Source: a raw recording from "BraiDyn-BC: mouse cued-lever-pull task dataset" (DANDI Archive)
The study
Cortex-wide calcium imaging and behaviour were recorded as 25 water-restricted, head-fixed mice learned over 15 sessions to pull a lever with the right forelimb within 1 s of a tone and hold it for water. Rest and, under anaesthesia, sensory stimulation were also recorded.

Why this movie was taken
It is one routine excerpt, not chosen for its content: awake female VG1-GC#127 (VGluT1-Cre::Ai162, 199 days), training day 5. GCaMP6s in excitatory neurons reports population calcium, not single cells, through intact skull. Olfactory bulbs top, visual cortex bottom, left hemisphere left. Left panel: blue-excited fluorescence, fixed contrast. Right: blue dF/F minus violet (calcium-insensitive) dF/F, against each pixel's 25th percentile in the clip; brighter is more active; black -7.6%, white +33.8%. Blood-flow signal may remain on vessels. Nine raw frames averaged per frame, about 0.3 s apart, 0-59.4 s; brief events blur. Motion-corrected by the authors; no bleaching correction stated; scale not recorded. Tones (0.2 s): 3.8 and 45.2 s (successful pulls; water 4.2, 45.7 s); 19.5, 33.1 and 38.1 s (missed). Longest lever pulls: 4.1-7.7, 46.9-52.6 s; other pulls and licks occur between, many outside trials.

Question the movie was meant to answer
How does activity across dorsal cortex relate in place and time to tones, pulls, licking, water and body movement, if at all?

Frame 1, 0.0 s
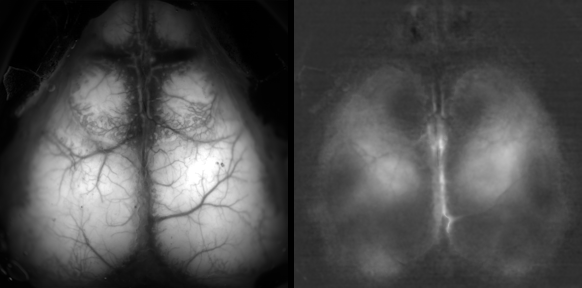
Excitatory neurons across the dorsal cortex carry GCaMP6s, so each patch of signal pools calcium from many cells and their processes, weighted toward upper layers. Frontal motor areas lie behind the olfactory bulbs, limb, trunk and face somatosensory areas behind and lateral to them, retrosplenial cortex along the midline and visual cortex at the back. These areas are linked by thalamic, long-range cortical and callosal connections, so in other mouse work movement and arousal engage much of this sheet, often in both hemispheres. The recording can test whether tones, right-forelimb pulls, licks and water add distinct patterns to that shared activity, with a left-hemisphere bias the expected sign of right-limb control.

Before the first tone, the cortex is already active: roughly matched central patches, probably limb and trunk somatosensory cortex, stand about 18% above their low-activity reference, extending forward and sideways, with the right patch broader. Weaker foci occupy the posterior edge near visual cortex, while medial frontal cortex stays low. No cue can explain this pattern, but the clip opens during a lever pull that ends at 0.2 s, with a lick contact at 0.0 s, so movement already under way is a likely source. The sharp midline streak and its branch follow the sagittal sinus and a draining vein, so they probably reflect uncorrected blood signal rather than neuronal firing.

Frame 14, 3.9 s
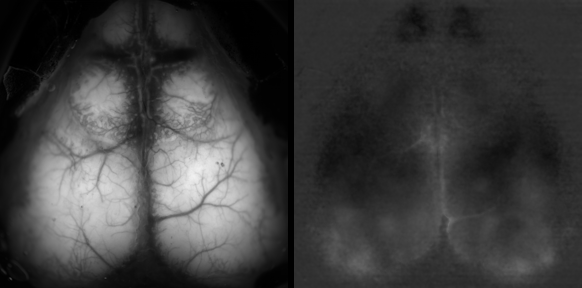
The limb and trunk somatosensory activity subsides before any cue, after the opening pull and lick contact have ended. Both central patches fade over about 2 s, a pace set partly by slow GCaMP6s decay, and this territory then falls below its reference. Activity moves elsewhere as it does: the olfactory bulbs brighten briefly near 0.9-1.8 s, perhaps with sniffing, and a left posterior visual focus lasts to about 2.1 s. A strong right lateral focus, probably whisker somatosensory cortex, then appears by 2.7 s, joined by a weaker left one and bilateral frontal activity at 3.0 s. Medial posterior cortex, probably retrosplenial, rises on both sides by 3.3 s. By 3.9 s modest signal remains along the posterior visual margins.

This sequence precedes the tone and no pull or lick is recorded during it, so spontaneous whisking, posture or arousal changes are likelier drivers. The current averaged frame includes the tone and probably the first 0.1 s of the pull and licking that start at 4.1 s; no clear left motor bias is present. The midline vessel streak vanished by 0.6 s, after the opening lick contact, and returns faintly only now as licking starts. That timing fits brain motion or a venous pressure change better than slow blood-volume change.

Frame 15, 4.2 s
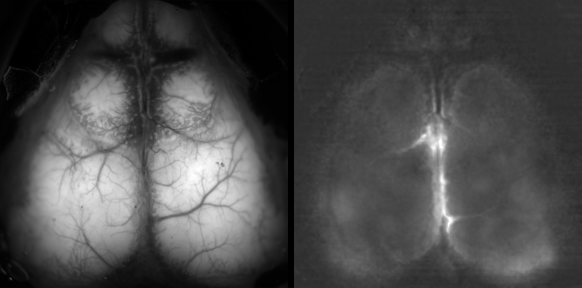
The successful pull and a licking bout both begin at 4.1 s, and the clearest response is vascular. The superior sagittal sinus and the veins joining it on both sides brighten sharply in about 0.3 s, to some 22% above the tissue beside them. The signal follows vessel walls and branches, and the sinus also brightens in the raw fluorescence. Falling blood absorption, through pressure-driven venous emptying or a slight brain shift as the mouse licks, braces and pulls, therefore fits better than neuronal firing. Licking and pulling start together here, so this frame cannot say which matters. Ordinary activity-driven dilation usually takes longer.

Excitatory populations in lateral and central cortex rise more modestly, from below reference to slightly above it on both sides, and the olfactory bulbs recover too. This broad lift could be early tone-, lick- or pull-related activity, but a shared optical change could contribute. Posterior visual activity persists, more strongly on the right. Left forelimb motor cortex shows no distinct focus, though slow GCaMP6s and averaging may hide its onset. Water arrives too late to explain most of this frame.

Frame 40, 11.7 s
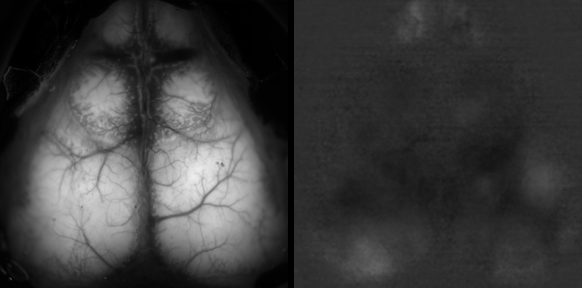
The rewarded pull is followed by a strong, largely bilateral rise in excitatory population activity. It starts by 4.5 s, within 0.4 s of the first lick and pull, and by 5.1 s spans anterolateral frontal cortex and the central limb and trunk somatosensory areas, somewhat stronger in left anterolateral cortex. Medial frontal cortex joins weakly and returns to reference by about 6.3 s. Pulling, water and continuous licking (4.1-9.7 s) overlap here, so this slight left bias is only weak evidence for right-forelimb control; lateral frontal and face areas may also be driven by licking.

The anterolateral component shrinks by 6.6 s, but the paired central patches persist and spread laterally again by 9.3-10.5 s. This outlasts the first pull, but the mouse pulls again at 8.1-9.8 s, keeps licking to 9.7 s and moves more than its session average throughout. Continuing movement and limb feedback can therefore sustain these areas without any new cue or reward. They fall within about 1.5 s of the last pull and lick, and by 11.7 s most of this territory is below reference, leaving a left posterior visual focus, a right lateral focus and weak olfactory bulb signal.

The venous signal fluctuates through the licking bout, still strong at 8.4 s, and is gone by 9.9 s, just after the last lick, while cortical patches remain. That supports a separate vascular or brain-motion origin tied to licking or bracing.

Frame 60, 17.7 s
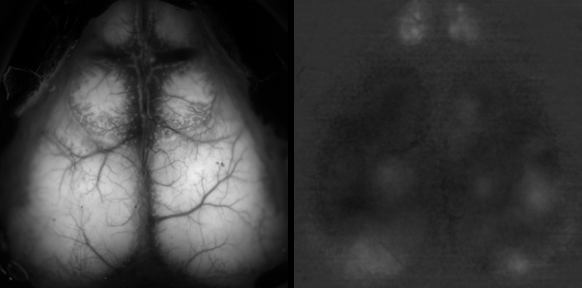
A second widespread cortical episode rises and fades with no tone or water, but with self-paced licking (13.1-16.2 s) and lever pulling (13.2 and 13.8-16.2 s), so neither cue nor reward is needed to produce this pattern. Medial cortex leads: from 12.3 s, 0.8 s before the first lick, retrosplenial and adjoining medial frontal populations are active on both sides while limb and trunk somatosensory cortex stays low. The sinus and right vein remain dark within this band, so it is probably neuronal. A similar medial posterior rise preceded the first pull, but two cases cannot establish a preparatory role.

By 13.8 s activity spans most of both hemispheres, strongest in right central cortex, which also brightens in raw fluorescence. The central patches outlast the rest and the movement itself, fading by 17.7 s to weak central, right lateral and posterior visual foci. The mouse moves well above its session average at 14-16 s, so licking, pulling and limb feedback are the likely drivers; no left bias marks right-forelimb control.

The sinus brightens at 13.2 s as licking begins, dims at 14.4 s, brightens again at 15.0-15.6 s while cortical activity declines, and goes dark as the bout ends. This strengthens the vascular or brain-motion reading and ties it to licking. Olfactory bulb activity peaks late, near 16.5 s, perhaps with sniffing.

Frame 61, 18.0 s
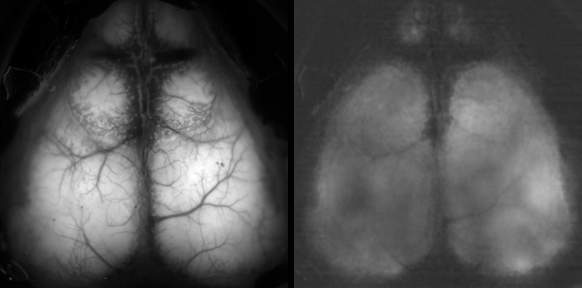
Excitatory populations across both hemispheres switch from near or below reference to clearly active within about 0.3 s, 1.5 s before the next tone, so the cue cannot be the trigger. The olfactory bulbs do not rise with the cortex, and the sinus and large veins stay darker than the tissue around them. A lighting change or the venous effect seen at 4.2 s therefore explains this poorly, and a near-synchronous neuronal rise fits better.

The surge is uneven. The right lateral focus already present at 17.7 s, probably whisker somatosensory cortex, strengthens and spreads, joined by right medial frontal and posterior visual cortex. Medial frontal cortex, low after the rewarded pull, now takes part, while limb and trunk territory is relatively weak and a left lateral patch lags. A whisking bout or arousal shift, perhaps with stronger left-whisker input, is a plausible guess; the right bias argues against simple right-forelimb control.

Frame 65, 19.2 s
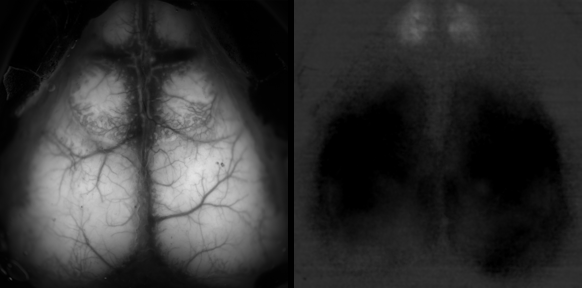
The surge proves brief: excitatory populations peak near 18.3 s, then quiet almost together, before any tone. At the peak, medial frontal cortex is active on both sides, while the right lateral and posterior visual foci stay strongest. By 18.6 s most territory has collapsed, leaving medial frontal bands, bilateral lateral patches and right visual cortex; by 19.2 s both hemispheres lie largely below reference. Limb, trunk and neighbouring lateral cortex reach the display floor, so the true depth of the pause there is hidden.

Because the reference is this clip's low percentile, not silence, the trough probably reflects a synchronous pause that removes ongoing firing too. No pull or lick has been recorded since 16.2 s, so the end of either movement cannot explain a fall this late; a whisking or arousal change still could. The fall is fast for GCaMP6s decay alone, and delayed blood-volume absorption, incompletely removed by violet subtraction, may deepen it. The olfactory bulbs hold slightly above their level at the peak, arguing against dimmer illumination.

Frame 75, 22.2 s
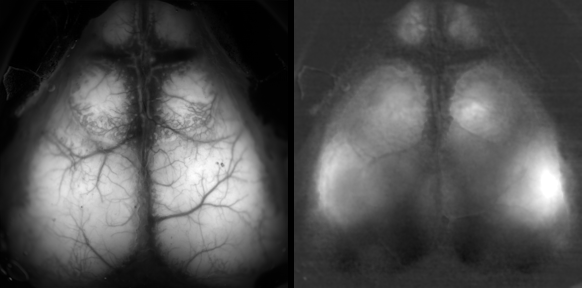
After the missed tone at 19.5 s, excitatory populations recover from their trough in sequence. Paired medial frontal foci and posterolateral patches, probably lateral visual cortex, emerge by 19.8 s, just before licking starts at 20.0 s, and strengthen by 20.1 s. Their timing fits a tone response, but rebound from the pause or preparation to lick could also produce it. The sinus and its veins brighten abruptly at 20.1 s, with the first licks and 0.7 s before the lever is pulled, so the venous signal here goes with licking rather than pulling.

Bilateral limb and trunk somatosensory cortex and anterolateral cortex then dominate by 20.7 s as licking continues and a late, unrewarded pull is made (20.8-21.6 s). Body movement is twice its session average, and the central patches outlast the venous signal through 21.9 s, consistent with movement and limb feedback.

By 22.2 s, 0.6 s after licks and pull end, activity has shifted sharply to both lateral somatosensory areas and medial frontal cortex, with stronger right foci, while posterior visual cortex falls. In other mouse work, whisker sensory and motor areas activate together like this, so a whisking bout or left-whisker contact is plausible. A direct response to the tone, 2.7 s earlier, is less likely.

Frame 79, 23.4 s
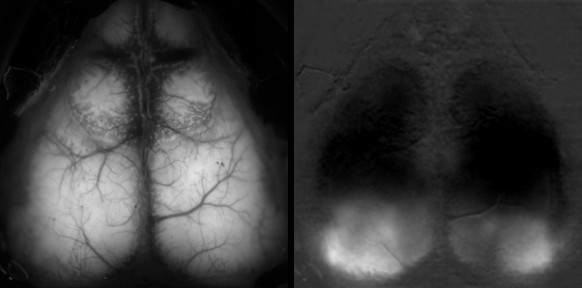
Excitatory activity collapses across the cortex, then returns mainly in the visual areas. The lateral somatosensory and medial frontal foci fade together over about 0.6 s, probably as a whisking bout or arousal burst ends. By 23.1 s nearly the whole dorsal cortex lies below reference, resembling the 19.2 s pause, while the olfactory bulbs fade slightly later.

Within the next 0.3 s visual cortex surges on both sides, to about 24% on the left and 15% on the right, strongest posterolaterally, with a weak lift in neighbouring retrosplenial cortex. Frontal and somatosensory populations stay suppressed or sink further, so this is a regional switch rather than global arousal. Shared visual input, an eye movement or a rebound from the pause could drive it; the tone came 3.9 s earlier, making a direct response unlikely. Embossed edges on vessels and skull reflect a shift of only about a fifth of a pixel, and the load sensor shows the mouse almost still over 22-24 s with no lick or pull, so gross body movement is an unlikely cause. Delayed blood absorption may deepen the anterior trough.

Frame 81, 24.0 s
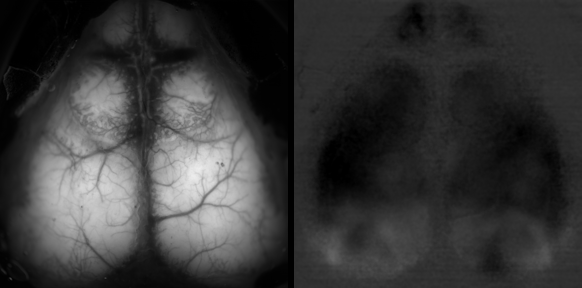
Visual cortex activity proves as brief as the earlier bursts. Visual populations on both sides weaken modestly by 23.7 s, then drop sharply by 24.0 s. The fall is uneven: a patch in each hemisphere, probably within primary visual cortex, dims most, while surrounding tissue, especially laterally, keeps weak signal. Higher visual areas may therefore outlast primary cortex, although local blood absorption could deepen these patches and hasten a decline that is quick for GCaMP6s.

Somatosensory and frontal populations recover toward reference as visual cortex falls. Medial territory beside the midline lifts faintly first, at 23.7 s, then central limb and trunk cortex follows, while lateral somatosensory cortex stays lowest, particularly on the left. These opposite changes cannot come from uniform dimming and fit release from the anterior pause. The olfactory bulbs fall below reference, so recovery is not global. Vessel embossing also fades, suggesting the brain has settled, and no cue or clear left motor focus accompanies the change.

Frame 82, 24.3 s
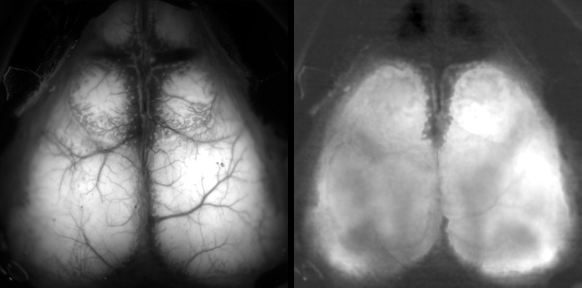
Excitatory populations across both hemispheres fire nearly together, taking the dorsal cortex from mostly below reference to about 23% above it within about 0.3 s, the broadest surge so far. Raw fluorescence brightens too, while the olfactory bulbs stay low and the sinus and large veins stay darker than the tissue, so a lighting or venous effect explains this poorly.

The surge peaks in right medial frontal cortex and right lateral, probably whisker, somatosensory cortex, with strong posterior visual rims on both sides. Limb and trunk cortex and the presumed primary visual patches lag. This layout resembles the 18.0-18.3 s burst, suggesting a recurring network state. The lateral cortex was most suppressed at 24.0 s yet is now among the most active, so this is more than gradual recovery.

An uncued lever pull and licking both start at 24.5 s, within this averaged frame. The rise may therefore belong to movement preparation or onset, or be a rebound or arousal burst from which the mouse then moves; 0.3 s averaging cannot order them. The last tone was 4.8 s ago, and the right bias gives no sign of lateralised right-forelimb control.

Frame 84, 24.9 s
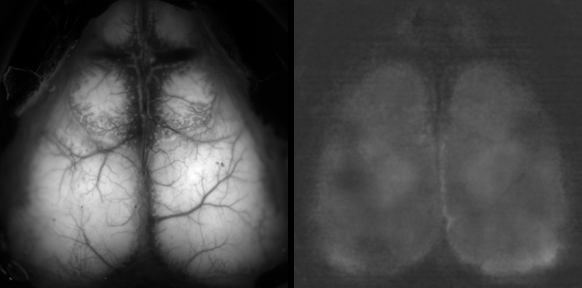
The surge ends within about 0.6 s, as excitatory populations quiet together across both hemispheres although an uncued pull (24.5-24.8 s) and licking are under way. By 24.6 s the strongest foci, right medial frontal and right lateral somatosensory cortex, have merged into a moderate, fairly even signal. By 24.9 s most cortex sits only slightly above reference, and raw fluorescence has dimmed too. This drop is quick for GCaMP6s decay alone, so delayed blood absorption may deepen it. The posterior visual rims outlast the rest, especially on the right. Limb and trunk cortex, relatively weak at the peak, now stands out faintly on both sides, perhaps with limb feedback, while a left lateral patch is lowest. Unlike the burst at 18.3 s, this one has not yet been followed by a deep trough.

The sinus and its vein junctions brighten at 24.6 s while cortex is falling, as licking begins, then fade. The signal hugs one flank of the sinus, favouring a small brain shift or venous pressure change with licking or bracing. The olfactory bulbs recover to near reference, so the decline is cortical rather than uniform dimming. No tone accompanies it.

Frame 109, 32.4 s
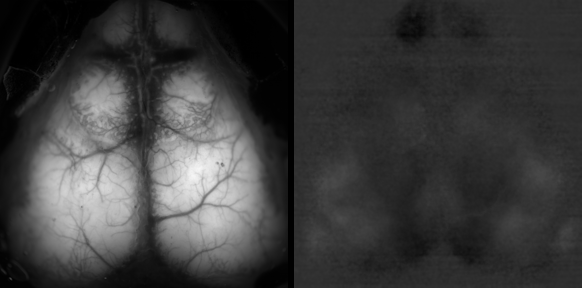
Between tones, excitatory populations burst, pause and switch regions, so the cortex changes state without a cue. Limb and trunk somatosensory patches outlast the last burst while licking continues to 26.1 s and the lever is pulled again, then a deep trough covers both hemispheres at 26.7-27.3 s. At 27.9 s nearly all dorsal cortex surges to about 21% above reference, limb and trunk areas included, with no tone, pull or lick recorded and the olfactory bulbs low. This is the clearest case of a burst arising without any recorded behaviour.

The paired central patches are what remains of it at 28.5-28.8 s. A second burst at 29.4 s is different: medial frontal and lateral, probably whisker, somatosensory cortex reach about 30% on both sides around a weak central band, as the lever moves briefly (29.2-29.4 s) without licking. The bulbs are above reference this time, so whisking with sniffing is plausible. By 30.3 s only anterolateral frontal cortex is active, very strongly and symmetrically, with everything behind it below reference. In other mouse work tongue and jaw motor areas lie nearby, but no lick contact comes until 31.2 s.

At that contact the sinus and veins on both sides brighten, with little cortical activity and no pull, again tying the venous signal to licking. By 32.4 s most cortex sits near reference, with weak lateral and posterolateral patches and low bulbs.

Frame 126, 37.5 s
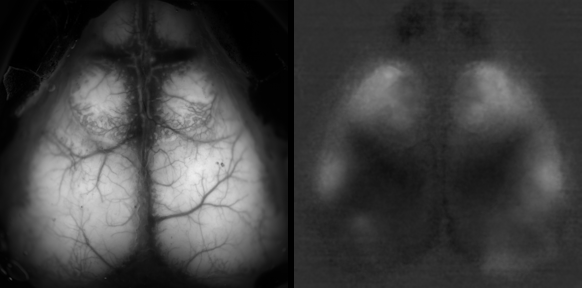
The missed tone at 33.1 s falls within a medial-to-widespread sequence that starts before it. Faint medial frontal and probable retrosplenial bands are already visible at 32.7 s and strengthen through 33.3 s, with a right lateral focus, while left central and lateral cortex lies well below reference. At 33.6 s, about 0.5 s after tone onset, both hemispheres surge to about 15%, strongest in medial frontal and limb and trunk cortex and weak in visual cortex. Licking begins only at 33.9 s, as this falls, with a brief, late pull at 34.2 s. The same medial lead preceded self-paced licking at 12.6-13.8 s, so preparation to lick or a recurring state fits as well as a tone response.

The sinus and veins brighten with the licks (33.9-34.8 s), and limb and trunk patches linger, suggesting body movement; cortex then quiets by 36.6 s to a faint retrosplenial pair.

At 37.2 s anterolateral frontal cortex activates alone and symmetrically, as at 30.3 s, and by 37.5 s, 0.6 s before the next tone, medial frontal and lateral somatosensory populations join while central cortex stays low. No lick or pull has been recorded since 34.9 s. Jaw or whisker movement without spout contact is possible, but so is the start of another burst.

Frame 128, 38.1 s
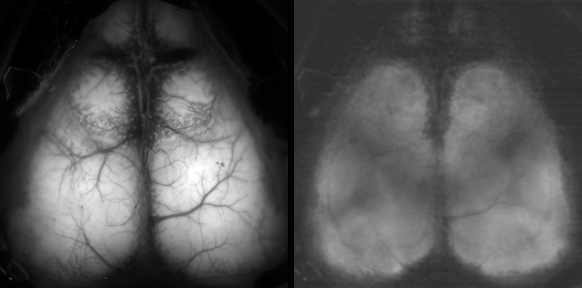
Excitatory populations fire almost together across both hemispheres and begin to quiet before the 38.1 s tone could act. By 37.8 s the anterolateral frontal and lateral somatosensory activity has expanded into one of the strongest surges so far, about 24% on average, peaking in posterior visual cortex, especially on the right, and in right medial frontal and lateral cortex, while bands within limb and trunk territory lag. By 38.1 s the same layout persists at roughly half the strength. Dark vessels and still-low olfactory bulbs at the peak argue against a lighting or venous cause.

This resembles the 18.3 and 24.3 s bursts, supporting a recurring network state, perhaps tied to arousal or whisking. The anterolateral foci of 37.2-37.5 s may have been its leading edge. The mouse was nearly still and neither licked nor pulled as it rose; brief licks begin only at 38.3 s, without a pull. The fall is quick for GCaMP6s decay, so a brief optical contribution remains possible. The bulbs recover late, as after the 24.3 s burst. The tone thus arrives on a falling response, which will confound any evoked signal.

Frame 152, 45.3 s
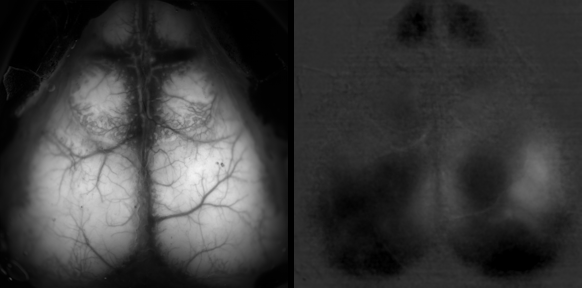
The missed 38.1 s tone is followed by brief licks (38.3-38.5 s), venous brightening and no distinct evoked cortical pattern; the olfactory bulbs brighten as excitatory populations fall, and cortex enters another pause, deepest near 39.6 s. By 40.2-40.5 s a strong bilateral burst has followed, highest in lateral and posterolateral visual cortex, with limb and trunk somatosensory cortex almost excluded and the bulbs low. Licks and a momentary pull then come at 41.1-41.4 s, the sinus brightens, and limb and trunk populations activate at 41.4-41.7 s as the rest wanes. Movement feedback therefore explains this late central activity at least as well as a later phase of the burst.

After a quiet period at 42.9 s, and weak lateral foci, probable retrosplenial and medial frontal populations rise together at 43.8-44.1 s, before the tone. A single lick bout begins at 44.1 s. A similar rise preceded the first success and self-paced licking, so it does not specifically predict a successful pull. At 45.3 s, barely into the successful trial and before pull or water, right lateral, probably whisker, cortex is active while visual, left central and left lateral cortex is suppressed. No left forelimb motor focus is evident; slow GCaMP6s may hide its onset.

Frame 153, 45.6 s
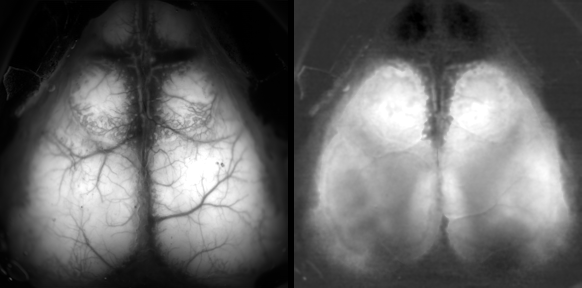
Excitatory populations across both hemispheres surge within about 0.3 s, roughly 0.4 s after the tone, as the successful pull is made (45.7 s, very brief). Frontal motor cortex peaks on both sides at the display ceiling. The paired medial posterior areas, probably retrosplenial, and right lateral cortex are also strong, while limb and trunk, left lateral and especially visual cortex rise less. Raw fluorescence brightens too, but the olfactory bulbs stay low and the frontal sinus stays dark, so lighting or the venous effect cannot easily explain this. No lick is recorded yet.

Strong frontal activity is not special to this trial: medial frontal cortex reached similar levels in the uncued bursts at 24.3, 29.4 and 37.8 s. Tone-triggered movement preparation, the pull itself and arousal are all plausible drivers; water at 45.7 s comes too late to start the rise. The left frontal peak is slightly broader, as right-forelimb control would predict, but display saturation and equally strong right frontal activity make this weak evidence. The first success showed only a modest cortical lift at similar latency, so a chance overlap with the recurring burst remains possible.

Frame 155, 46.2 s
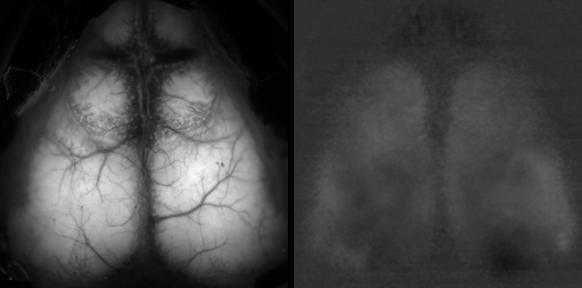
The surge collapses in about 0.6 s, with excitatory populations quieting together despite water delivery at 45.7 s. Frontal motor and probable retrosplenial cortex lose their peaks by 45.9 s, and by 46.2 s both hemispheres lie near or slightly above reference, with raw fluorescence dimmer too. Weak activity remains in left frontal and bilateral lateral cortex, while right visual cortex, already relatively weak at the peak, falls below reference.

The olfactory bulbs recover as cortex falls, so the dimming is not uniform. This quick, shared decline, with late bulb recovery, matches the uncued bursts, as does the strong frontal activity at its peak. That strengthens the chance that this was a recurring state coinciding with, or triggered by, the trial. The fall is rapid for GCaMP6s decay, so a brief optical contribution is possible.

No reward response is evident yet, and no lick has been recorded since the water arrived. In the first success licking started with the pull, and cortex rose within 0.4 s of it. The sinus shows no bright streak here although a successful pull has been made, so the venous brightening does not follow pulling; the missing element is licking.

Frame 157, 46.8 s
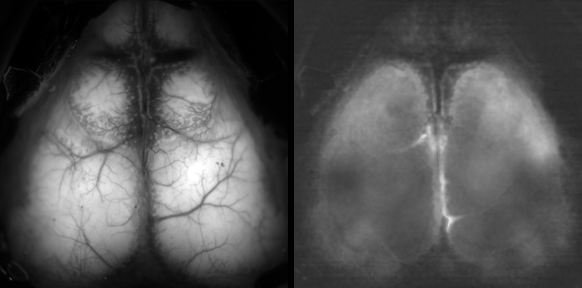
Anterolateral cortex now activates on both sides 0.3 s after licking starts and about 1.1 s after water, from populations that had sunk close to reference at 46.5 s. By 46.8 s the rise is strongest in right lateral cortex, while medial frontal patches, left lateral and posterior cortex lag. In the first success the same anterolateral rise also came 0.4 s after the first lick, but only 0.3 s after water, so licking times it better than reward does. Tongue and jaw motor and face sensory areas are a plausible source. The long pull at 46.9 s is another. The bias was left then and is right now, which does not support consistent right-forelimb control.

The sinus and its veins brighten at 46.5 s, with the first lick, before the lever is pulled again and while cortex is still quiet, then strengthen. Blood flow responding to this cortical rise cannot explain that order. Licking or bracing that slightly shifts the brain or empties veins fits better, and faint edges around frontal vessels favour some shift. The 0.8 s between the brief pull and this brightening separates the venous signal from pulling.

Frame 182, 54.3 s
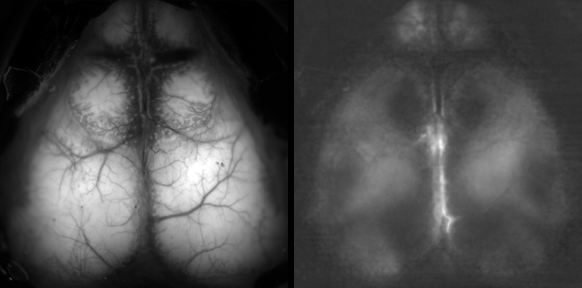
The long pull (46.9-52.6 s) coincides with the steadiest somatosensory activity so far. Anterolateral activation gives way by 48.0 s to strong bilateral limb and trunk patches, with weaker visual activity. Excitatory populations there stay roughly 10-22% above reference through the hold and through a second pull from 53.1 s, while medial frontal cortex stays low. Several seconds exceed GCaMP6s decay alone. The mouse also licks without a recorded break from 46.5 s and moves at about twice its session average, so posture, limb feedback and licking can all sustain these areas and cannot be separated here. The first long pull had the same sequence and the same overlap, and similar patches accompanied the shorter lick-and-pull bouts at 13-16 and 20-22 s. The right patch is generally brighter, so right-forelimb control is not lateralised to the left.

The olfactory bulbs peak near 49.5 s and stay above reference, dipping at 52.5 s, perhaps with sniffing. The sinus signal is gone at 49.2 s mid-hold, returns at 49.8 s, then fluctuates strongly from 52.2 to 54.3 s, across the half-second release and the next pull. Venous signal therefore does not track pulling or steady limb activity. It occurs within the licking bout but is not constant during it, which fits momentary shifts of the brain or of venous pressure.

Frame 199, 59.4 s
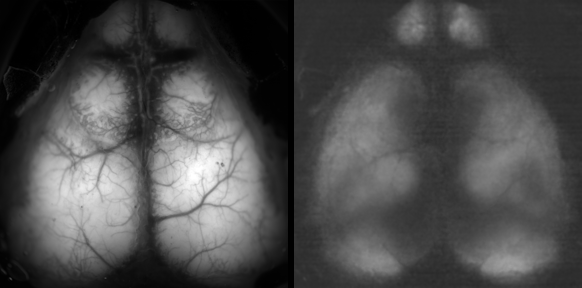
Limb and trunk somatosensory populations stay active on both sides through the second pull, which ends at 55.3 s just after licking stops, and brighten to about 17% by 56.1 s, 0.8 s after release. Slow GCaMP6s decay cannot produce that rise, so holding the lever is not required; grooming, posture or other limb movement may drive it. The activity then fades within about a second as the mouse becomes still.

By 57.0-57.6 s frontal cortex is near reference, while visual cortex, first active mainly on the left, becomes active on both sides. Licks and brief pulls resume at 57.8-59.0 s. Central and anterolateral somatosensory areas rise again from 57.9 s, and by 58.5-58.8 s visual cortex peaks, more strongly on the right. Medial frontal and probable retrosplenial cortex rise less, unlike in the brief bursts, so renewed movement recruits this pattern without a tone.

The sinus signal disappears by 55.5 s with the last lick, stays off while the patches are at their strongest at 56.1 s, returns at 57.9 s with new licks and is gone by 59.4 s, further separating it from cortical firing. Across the clip, limb and trunk activity follows body movement, while brief bilateral bursts follow neither tones nor right-forelimb control consistently, though one minute with two successes cannot exclude weaker task responses.

